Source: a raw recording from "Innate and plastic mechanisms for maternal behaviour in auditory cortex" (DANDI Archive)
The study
Isolated pups emit ultrasonic distress calls, and virgin females can learn to retrieve them while co-housed with a mother and litter. The authors imaged calcium in excitatory or inhibitory neurons of female auditory cortex during pure tones, pup calls and calls morphed in tempo, in pup-naive and pup-experienced animals.

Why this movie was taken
It samples inhibitory neurons in left auditory cortex of an experienced (co-housed) virgin, mouse EV40 (C57BL/6), in vivo, while pup calls with changed intervals between syllables were played. The session name includes 61f, listed as a prototype call; the other numbers in it are not explained. Two-photon imaging, one grey panel; a cell brightens as calcium rises with firing. The indicator is not named. The clip is raw frames 414-647 of 2020, about 3.9 frames/s, 0 to 58.11 s of clip time. Sound times and scale are not recorded. A 7-frame running mean (1.8 s) blurs fast changes; 1.3 px smoothing, fixed contrast, 1.5-fold enlargement. Motion and bleaching are uncorrected; fine flickering grain is photon noise. The picture may be rotated or mirrored.

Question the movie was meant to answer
Do inhibitory neurons in an experienced female change activity while calls of different tempo are played, and which cells, when and how strongly?

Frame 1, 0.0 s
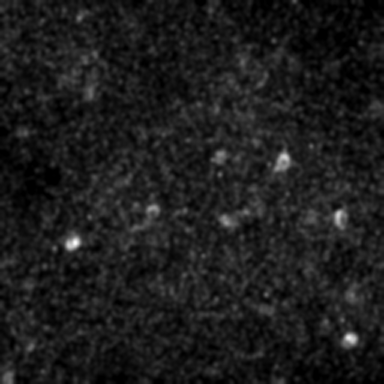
Inhibitory (GABA-releasing) interneurons make up this sparse population in the left auditory cortex of a female that has lived with pups. In cortex generally, such cells are about a fifth of neurons; sound drives them through thalamic and local excitatory input, and their GABA limits how strongly, and how briefly, excitatory neighbours fire. Spikes open calcium channels, so the indicator brightens with firing and fades over roughly a second as calcium is cleared. Calls with altered syllable intervals ask whether this inhibition follows tempo, which distinguishes a pup call from other sounds.

At this moment about half a dozen somata stand out from weakly fluorescent neuropil. Three show a bright rim around a darker centre, as expected when the indicator fills cytoplasm but is kept out of the nucleus; one of these tapers into what are probably proximal dendrites. Two compact cells, far apart on opposite sides of the field, look filled. They may be firing, but heavy expression, indicator in the nucleus, or a plane missing the nucleus would look the same. Dimmer somata nearby may be quiet, weakly labelled or partly out of focus. One frame gives a baseline without showing who is active; only changes within each cell can reveal that.

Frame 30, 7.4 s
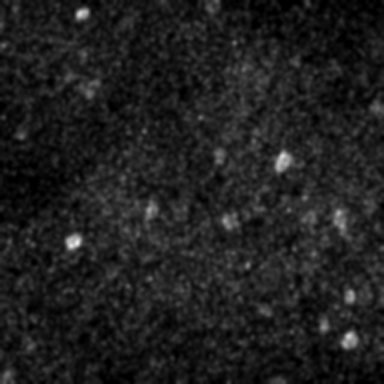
Three previously dim interneurons probably fire within about a second and a half of each other, while the surrounding neuropil brightens slightly, so a small part of the network may be sharing input. Two small somata beside the compact cell, on the side opposite the other compact cell, sharpen from blurred patches by about 5 s. Each reaches at least twice its starting level between 6.1 and 6.4 s, and both are fading by 7.4 s, as expected when calcium enters during spikes and is then cleared. The third cell, at the far edge of the field, rises last, from about 5.5 s to a peak near 7.4 s.

The tissue hardly moves sideways during this time, and larger somata keep their average outlines. The compact cell's brief change from filled to rimmed is of the kind photon grain produces and does not show that the plane moved, although a small depth shift cannot be excluded. The compact cell dims slightly while its small neighbours brighten, so the rise is selective. Without sound times, none of it can be tied to a call.

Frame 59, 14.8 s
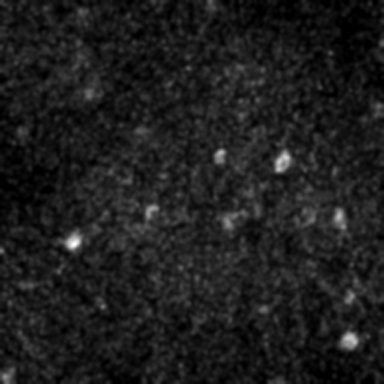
One small interneuron beside the compact cell gives the clearest sign of a burst of firing so far. It dims by 8.7 s, becomes far brighter by 10.0 s, is still bright at 11.3 s and is back near its dim level by 12.3 s. A fast rise and a fall over about two seconds suit spike-driven calcium entry followed by clearance. The soma stays in place and keeps its shape, which favours calcium over a change of focus.

It does not rise alone. Between about 9.5 and 10.5 s a central small soma climbs to about 1.7 times its level at 8 s, the far-edge cell shows a second, smaller peak, the compact cell brightens by about a quarter, and the other small neighbour gives a weak, brief rise. The neuropil rises a few per cent with them. This looks like a weak, shared event in which one cell responds far more strongly than the rest; sound or a change in brain state could provide the common drive. Most of these cells then settle, and the far-edge cell is nearly lost by 14.8 s, probably through calcium clearance.

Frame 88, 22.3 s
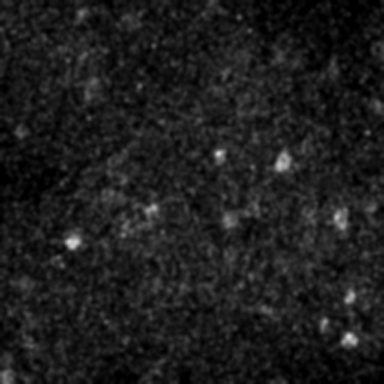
Sites of inhibitory activity appear one after another. The far-edge interneuron that brightened around 7 s is faint at 16.1 s, bright at 17.4 and 18.4 s, and faint again by 19.7 s. The large rimmed cell keeps its dark centre through the peak, so a brief burst of spikes followed by calcium clearance explains this better than drift.

Activity then passes to other cells. A soma in the corner of the field, far from all of these, rises by about two-thirds to a peak near 19.7 s. The small neighbour that had vanished beside the compact cell returns by 19.7 s, is strongest near 20.5 s and weakens by 22.3 s, while the cell that burst at 10 s brightens modestly with it. These last two may share input, since they also rose together near 6 s. The far-edge cell followed this pair earlier but now precedes it, arguing against a fixed sequence. The tissue stays almost still and the neuropil changes by only a few per cent, so this is sparse activity in a few cells rather than a broad rise.

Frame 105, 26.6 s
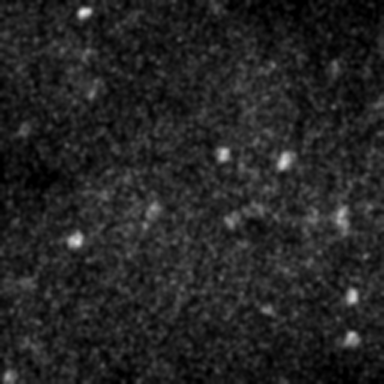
Several widely separated interneurons now become active together. The far-edge cell and the small cell that burst at 10 s are both dim at 23.8 s and clearly brighter by 24.6 s; the small cell peaks near 25.6 s, and both remain bright at 26.6 s. The far-edge signal outlasts its previous episode, suggesting repeated spikes rather than one short burst. The central small soma starts climbing at about 24.5 s and by 26.6 s is brighter than at any earlier time, and a faint soma in another part of the field also brightens to about 26 s. From about 25.5 s the neuropil, made of fine dendrites and axons, brightens as well.

This points to drive that reaches much of the labelled network, from sound or from a change in brain state. The tissue begins to slide sideways only from about 26 s, after the first cells have risen, so displacement did not start the activity; body movement may accompany the same change of state. The recruitment is still selective: the small neighbour fades by 23.8 s and barely returns, and the large rimmed cell holds steady.

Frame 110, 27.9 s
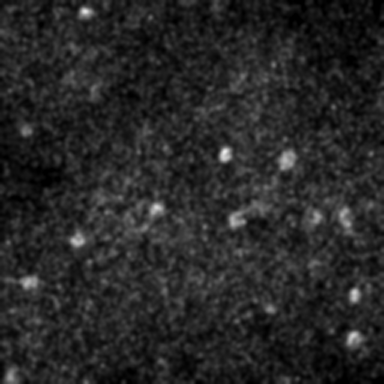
A broad rise in activity is spreading through part of this inhibitory network while the tissue shifts sideways, probably with a body movement. Between 26.6 and 27.9 s the neuropil climbs to about a fifth above its earlier level, so fine processes across the field brighten along with some somata. A hooked cell and the tapering central cell each become clearly brighter, the central small soma keeps climbing, and an interneuron near the field's edge comes up from almost nothing along with a thin process, probably a dendrite. Calcium entry during spiking would light both soma and dendrite.

The response is selective. The far-edge cell and the small cell that were active at 26 s dim a little, one filled cell falls by about a fifth, and the large rimmed cell hardly changes.

The sideways shift is about a third of a soma's width, and some depth change could come with it. But larger somata keep their average outlines through it, and in other cortical imaging cell bodies change brightness relatively little when displaced a few microns [PMC7318612]. Arousal or movement itself could drive the rise: cells of one inhibitory class, VIP interneurons, are known to be activated during movement in auditory cortex [PMC6751373].

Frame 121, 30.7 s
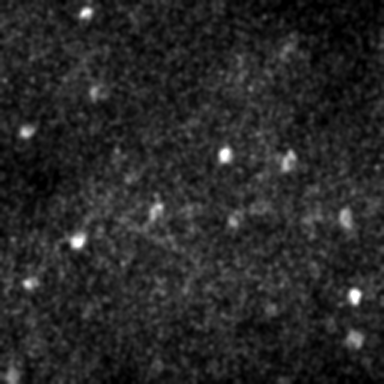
Different interneurons now peak one after another within the broad rise, with activity passing from one group to the next. The hooked cell and the edge cell with the thin process peak together near 28.7 to 28.9 s, and the tapering central cell near 29.4 s; the hooked and edge cells have faded clearly by 30.7 s. As they fade, the central small soma, the small cell near the edge, a filled cell on the other side and a small soma at that side's margin brighten, the last reaching its peak at 30.7 s. The far-edge cell rises with them. The neuropil stays about 15 to 20% above its earlier level.

The tissue stays at nearly the same displaced position during this handover, so sideways position cannot explain why some cells fall while others rise. Burst firing followed by calcium clearance fits the first group, and continuing or rising firing fits the second. The small changes in outline are within what photon grain produces, although a small change of depth cannot be excluded. The near-simultaneous rise of hooked, edge and central cells suggests that they share input.

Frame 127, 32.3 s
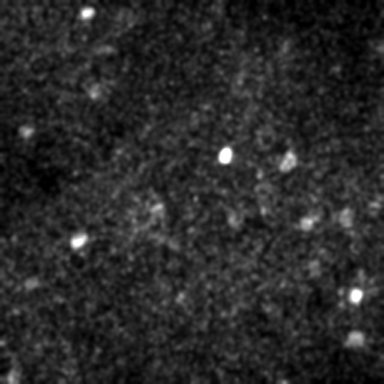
The broad rise reaches its height: about half of the labelled interneurons are well above their usual level, and the neuropil peaks near 32.0 s at about a quarter above its earlier brightness. The central small soma and the small cell near the edge are at the display's ceiling, with short bright points around the latter that are probably its processes. A filled cell on the other side and the far-edge cell are also bright, and another faint soma on that side peaks near 31.2 s. Between two bright cells, a soma barely above the neuropil at 30.7 s brightens steadily and peaks near 32.3 s, together with the neuropil. Shared excitatory drive, from sound or a change of arousal, would explain this.

Activity is not uniform even now. The edge cell and the small soma at the same margin fade while the others climb, and the hooked cell is back near its resting level. Their decline while the tissue holds its position suits calcium clearance after an earlier burst. A faint, elongated outline emerging from about 31.5 s could be a weakly labelled cell or a dendrite brightening.

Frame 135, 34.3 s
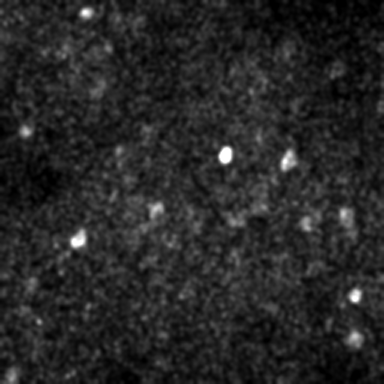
The broad activity begins to ease, but unevenly. The soma between two bright cells fades from 32.5 s and has lost about a third of its height by 34.3 s, as the neuropil falls from its peak to about a fifth above its earlier level. Its rise and fall with the neuropil, while the tissue stays in place, suit a modest burst of spikes followed by calcium clearance; neighbouring dendrites and axons may also contribute to so dim a signal. The small cell near the edge dims a little and loses the small bright points around it, probably processes whose calcium is falling.

Other cells have different time courses. The large rimmed cell, steady until now, rises by about a third to a peak near 33.5 s and then falls, perhaps firing late in the event. A distant filled cell dips and recovers. The brightest compact cell stays at the display's ceiling, which could hide changes in its calcium. The hooked cell remains at its resting level. Inhibition is therefore easing in some cells while it continues or increases in others.

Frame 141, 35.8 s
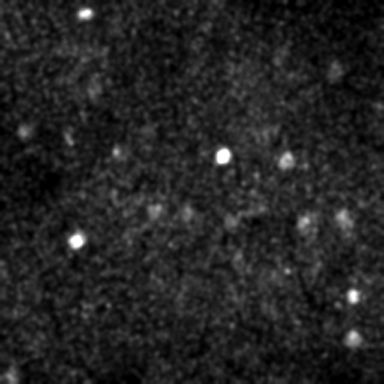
The tissue slides part of the way back toward its first position, yet the main active interneurons stay bright, which argues that their brightness comes from calcium rather than from where they lie. From 34.3 to 35.8 s the brightest central cell remains at the display's ceiling, and a filled cell on the other side and the far-edge cell reach their highest levels so far. The neuropil meanwhile falls to little more than a tenth above its early level, so broad activity is easing while a few somata keep firing. Sustained or repeated spikes would do this; slow clearance alone would not lift the filled and far-edge cells.

Other cells change in both directions. A faint soma toward the field's margin begins to brighten. In the centre, a soma lost in the neuropil emerges gradually from about 35.3 s as its closest labelled neighbour, the tapering cell, fades. A calcium rise in one and clearance in the other would explain this, although for cells so faint a small focus change could contribute. Nothing here suggests that all the interneurons rise or fall together.

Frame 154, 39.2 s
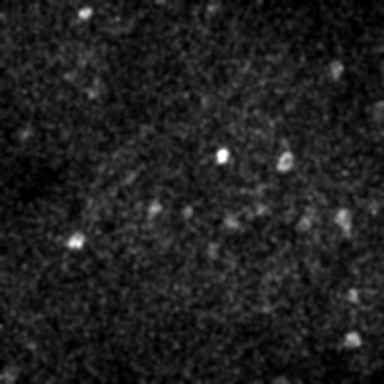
The long episode of activity ends in most interneurons, each on its own schedule. The small cell near the edge falls to less than half of its earlier height by 39.2 s while the compact cell beside it holds steady, as expected when firing stops and calcium is cleared. The filled cell on the other side drops from its peak within about two seconds. The brightest central cell leaves the display's ceiling only after about 38 s. The neuropil falls from about 13% to 6% above its early level, so fine processes quieten with the somata.

One small soma beside the tapering central cell has its own, later burst: it rises until about 37.4 s, roughly four times its usual signal, holds to 38.1 s and then dims by 39.2 s. A faint soma on the opposite side climbs steadily to a peak near 39 s. Late activity in these two while others decline suggests different inputs or different inhibitory classes.

The large rimmed cell shows its darker centre clearly and keeps its average shape, so the imaged depth has not visibly changed. Faint processes are too close to the grain to interpret.

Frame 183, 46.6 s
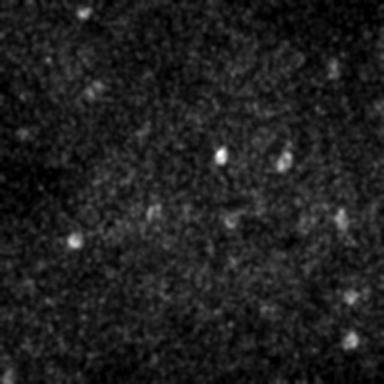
After a quiet spell, two interneurons on the same side of the field probably fire together. The neuropil is back at its early level between about 40 and 42 s. The edge cell that had been bright near 29 s, again almost invisible at 41.7 s, appears at 43.0 s, peaks at about 44.0 s and is nearly lost by 45.3 s. The tapering central soma rises and falls with the same peak. These two also rose within half a second of each other near 29 s, so a repeat strengthens the case for shared input. The hooked cell that had joined them then stays at rest now, and the tissue moves much less than it did at 29 s, which makes movement a poor explanation.

A weak, broader event surrounds this pair: the neuropil rises by about 8% near 43.3 s, the brightest central cell recovers from a dip at 41 s to a peak near 43.0 s, and a few other somata brighten slightly. The large rimmed cell dims by about a third near 42 s and recovers, perhaps from reduced firing or a brief loss of focus. The small cell near the opposite edge is brightest around 45.8 s, possibly firing later.

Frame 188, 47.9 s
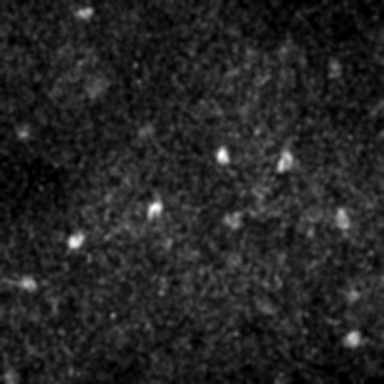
The two interneurons that rose together near 29 and 44 s probably fire together for a third time. The edge cell, barely above the neuropil at 46.6 s, brightens through 47.9 s, its thin process showing from 47.1 s. The tapering central soma climbs over the same interval, mostly after 47.1 s, and keeps its arched outline while becoming much brighter. Spikes filling soma and dendrite with calcium would explain this, and repeated joint rises favour shared input, from sound or a change in brain state.

The activity is again broader than the pair. The neuropil climbs to about 15% above its early level, the compact cell between the two brightens modestly, and the hooked cell and a small soma at the edge cell's margin are starting to rise, while the brightest central cell and the large rimmed cell change little. The tissue also begins to slide sideways, so the mouse may be moving and arousal is one possible drive. Movement alone is a weaker explanation, because the pair also rose at 44 s with much less displacement. Neither riser has begun to decline.

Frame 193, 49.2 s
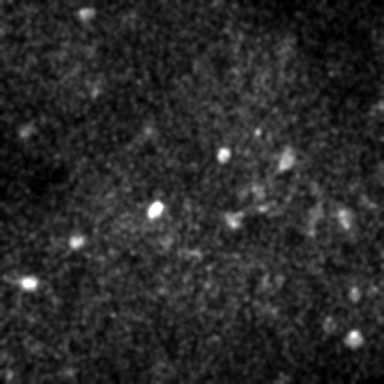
A second broad bout of activity is building, and the central and edge interneurons fire most strongly within it. The edge cell brightens most steeply from 48.1 to 48.6 s, then levels off near the display's ceiling; the central soma reaches the ceiling over the same period. A rise of more than two seconds, longer than the averaging alone would give a single brief burst, suggests repeated spikes. The neuropil climbs to almost a quarter above its early level, much as it did at 32 s. The hooked cell brightens too, with nearby short pieces that are probably its dendrites filling with calcium, and the small neighbour beside the opposite compact cell starts to return.

The bout is selective: the compact cell between the pair slowly dims, a faint soma on the far side is almost lost, and the large rimmed cell stays near its usual brightness. The central soma's arch fills into a solid oval, as expected once its dimmer part also nears the ceiling. The tissue slides sideways again, so a depth change may add to some signals, but the selective rises and falls fit firing better. Neither cell of the pair has begun to fall.

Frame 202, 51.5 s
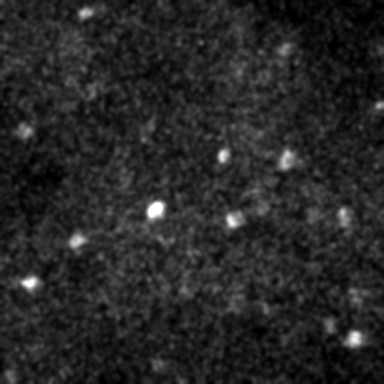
The second broad bout peaks and different interneurons leave it at different times. The neuropil is highest near 49.9 s, about a quarter above its early level, and is falling by 51.5 s. The hooked cell, seen as a soma with short branching extensions, rises to about two and a half times its resting level at 50.4 s; its extensions then fade and it remains a compact, blocky soma, bright on one side. Calcium filling and then leaving the proximal dendrites would give this sequence. The hooked cell also peaked with the central and edge cells near 29 s, so the three probably share input.

The edge cell stays bright until about 50.7 s, then dims as its thin process is lost, so its calcium is starting to clear. The central soma stays at the display's ceiling, where continued firing cannot be told from a hidden fall. The small neighbour beside the opposite compact cell peaks near 50.4 s, the compact cell rises by about a fifth, and a small soma at the edge cell's margin is still climbing. The brightest central cell dims instead, mostly after 50.2 s. The tissue is displaced to about where it lay around 30 s, so movement and activity again come together.

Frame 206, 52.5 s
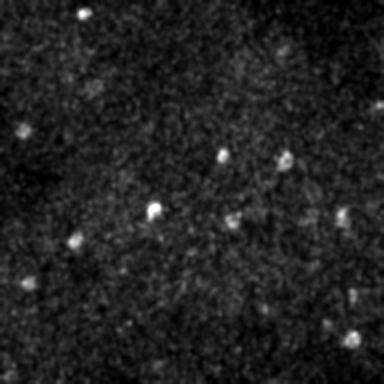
The broad bout is dying away, and the first interneurons to fire are clearing calcium. The edge cell dims steadily from 51.5 s and has lost much of its brightness by 52.5 s, while the compact cell between the pair holds its level. The hooked cell dims alongside it into a cup with a short projection, returning toward its resting outline. The neuropil falls to about a tenth above its early level, so processes across the field quieten with these somata.

The central partner remains near the display's ceiling but regains a notch on one side from about 52.2 s, restoring its arch. Calcium falling just below the ceiling would reveal this dimmer part, so saturation explains why it looked filled. The pair's declines cannot yet be compared properly.

Some cells are late. A small soma at the edge cell's margin peaks near 52.2 s as its neighbour fades, and the far-edge cell brightens from about 52.0 s. The tissue is sliding back at the same time, but it moves all cells together and so cannot by itself make some brighten while others fade.

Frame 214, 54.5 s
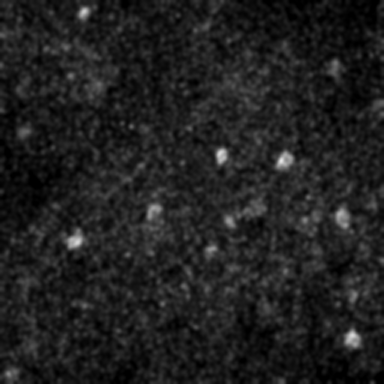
The central interneuron now probably clears calcium, the test earlier notes were waiting for. It leaves the display's ceiling around 53.2 s and is only modestly brighter than the neuropil by 54.5 s, yet keeps its arched outline, while the compact cell between the pair stays bright. A fall at constant shape favours the end of firing over loss of focus.

Its edge partner, already falling, is almost lost by 54.3 s. The two therefore rose together and both declined, which fits shared input, though the edge cell faded earlier; the central cell may have fired longer, or the ceiling hid the start of its fall.

The rest of the bout ends with them. The hooked cell is back at its resting level, the small soma on the pair's side fades from its peak at 52.2 s, and the neuropil is within about 5% of its early level. The far-edge cell peaks near 53.0 s and then dims, so it outlasts the others by a second or two. A faint soma on the far side, lost during the bout, returns, perhaps released from inhibition or simply back in focus. The tissue is now nearly still, so most of these declines are not produced by sideways movement.

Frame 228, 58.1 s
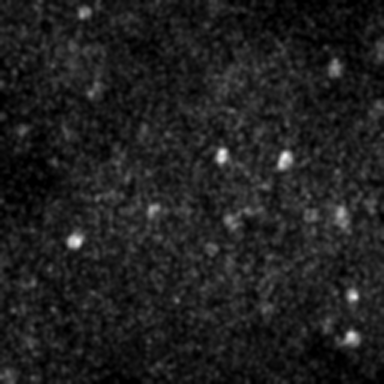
The small interneuron that burst at 10 s and stayed active from about 25 to 39 s now fires one of its strongest bursts. Its soma is barely above the neuropil until 55.0 s, clearly bright by 55.8 s, at or near the display's ceiling from 56.3 to 56.8 s, and falling by 57.6 s, though still well above its starting level at 58.1 s. It also reached the ceiling, for longer, between about 30.5 and 34 s, so the two peaks cannot be ranked. It stays compact and in place in almost motionless tissue, and the bright compact cell beside it changes little, so spike-driven calcium entry and then slower clearance fit better than drift. Its faint neighbour reappears from 55.8 s but stays weak.

Unlike the two broad bouts, this burst comes with almost no change in the neuropil. The brightest central cell rises by about half near 56 s, and a faint soma on the far side climbs to its highest level of the clip by 58.1 s, but neither matches the burst. Inhibition here therefore includes both bouts shared by many cells and isolated firing of single cells; without sound times, tempo dependence cannot be judged.

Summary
Inhibitory interneurons restrain nearby excitatory neurons by releasing GABA. Their spikes admit calcium, which brightens the indicator until it is cleared. For the first 24 s, activity was sparse: small groups of cells rose briefly near 6 to 7, 10, 17.5 and 20 s, the strongest being one small interneuron at 10 s. Two broad bouts followed. From about 24.5 to 39 s the neuropil brightened, peaking near 32 s about a quarter above its early level, and about half of the labelled somata rose, in changing order. From about 47 to 54 s a second, similar bout recruited a partly different set. A central cell and an edge cell rose together near 29, 44 and 50 s, joined by a hooked cell at 29 and 50 s. A final isolated burst in the small cell came near 56.5 s. The tissue slid sideways by about a third of a soma's width during both bouts, probably with body movement. Larger somata kept their average outlines, and other cells rose and fell while the tissue held one position, so changes in calcium explain most of what happened better than a sliding plane. A depth change cannot be excluded for the faintest cells.

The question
The movie answers this partly: some inhibitory neurons probably changed activity, but dependence on tempo cannot be judged without sound times. The best evidence is the small cell (8.7 to 12.3 s, 24.5 to 39 s, 55.0 to 58.1 s), the far-edge cell (16.1 to 19.7 s and from 24.5 s), and the central and edge pair (peaks near 29, 44 and 50 s). The strongest signals reached the display's ceiling, which hides their true peaks. Averaging blurs onset order. The two broad bouts coincide with movement, so arousal or movement may drive them rather than sound. With no naive animal for comparison here, the movie cannot show an effect of experience.

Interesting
1. Many interneurons and the neuropil brightened together in two bouts accompanied by tissue movement. Arousal or movement could recruit them; VIP interneurons are activated during movement in auditory cortex [PMC6751373], but a response to sound remains possible. In a recording from another experienced female, similar brightening occurred once without sideways movement, so displacement is not required. Confidence that this is activity is moderate. Recording running and pupil size with sound times, and imaging a calcium-insensitive marker, would separate the causes.

2. The central and edge interneurons rose and fell together three times, far more closely than when one trace is shifted in time against the other, while the compact cell between them followed a different course. Shared input to selected cells would explain it. Confidence is moderate, because there are only three episodes, two of them during movement. Motion-corrected traces over all 2020 frames would test it.

3. One compact central cell, dim for the first 24 s, was at the ceiling from about 31 to 38 s and stayed at least twice its early brightness to 58.1 s, although the neuropil had returned to baseline by 40 s. Prolonged firing is possible; a lasting focus change is less likely because larger somata kept their shapes, but it is not excluded. The small cell's episodes also lasted from about two to fourteen seconds, so burst length is not fixed for a cell. Targeted spike recording, with markers such as parvalbumin, somatostatin or VIP, would show what sets these durations.

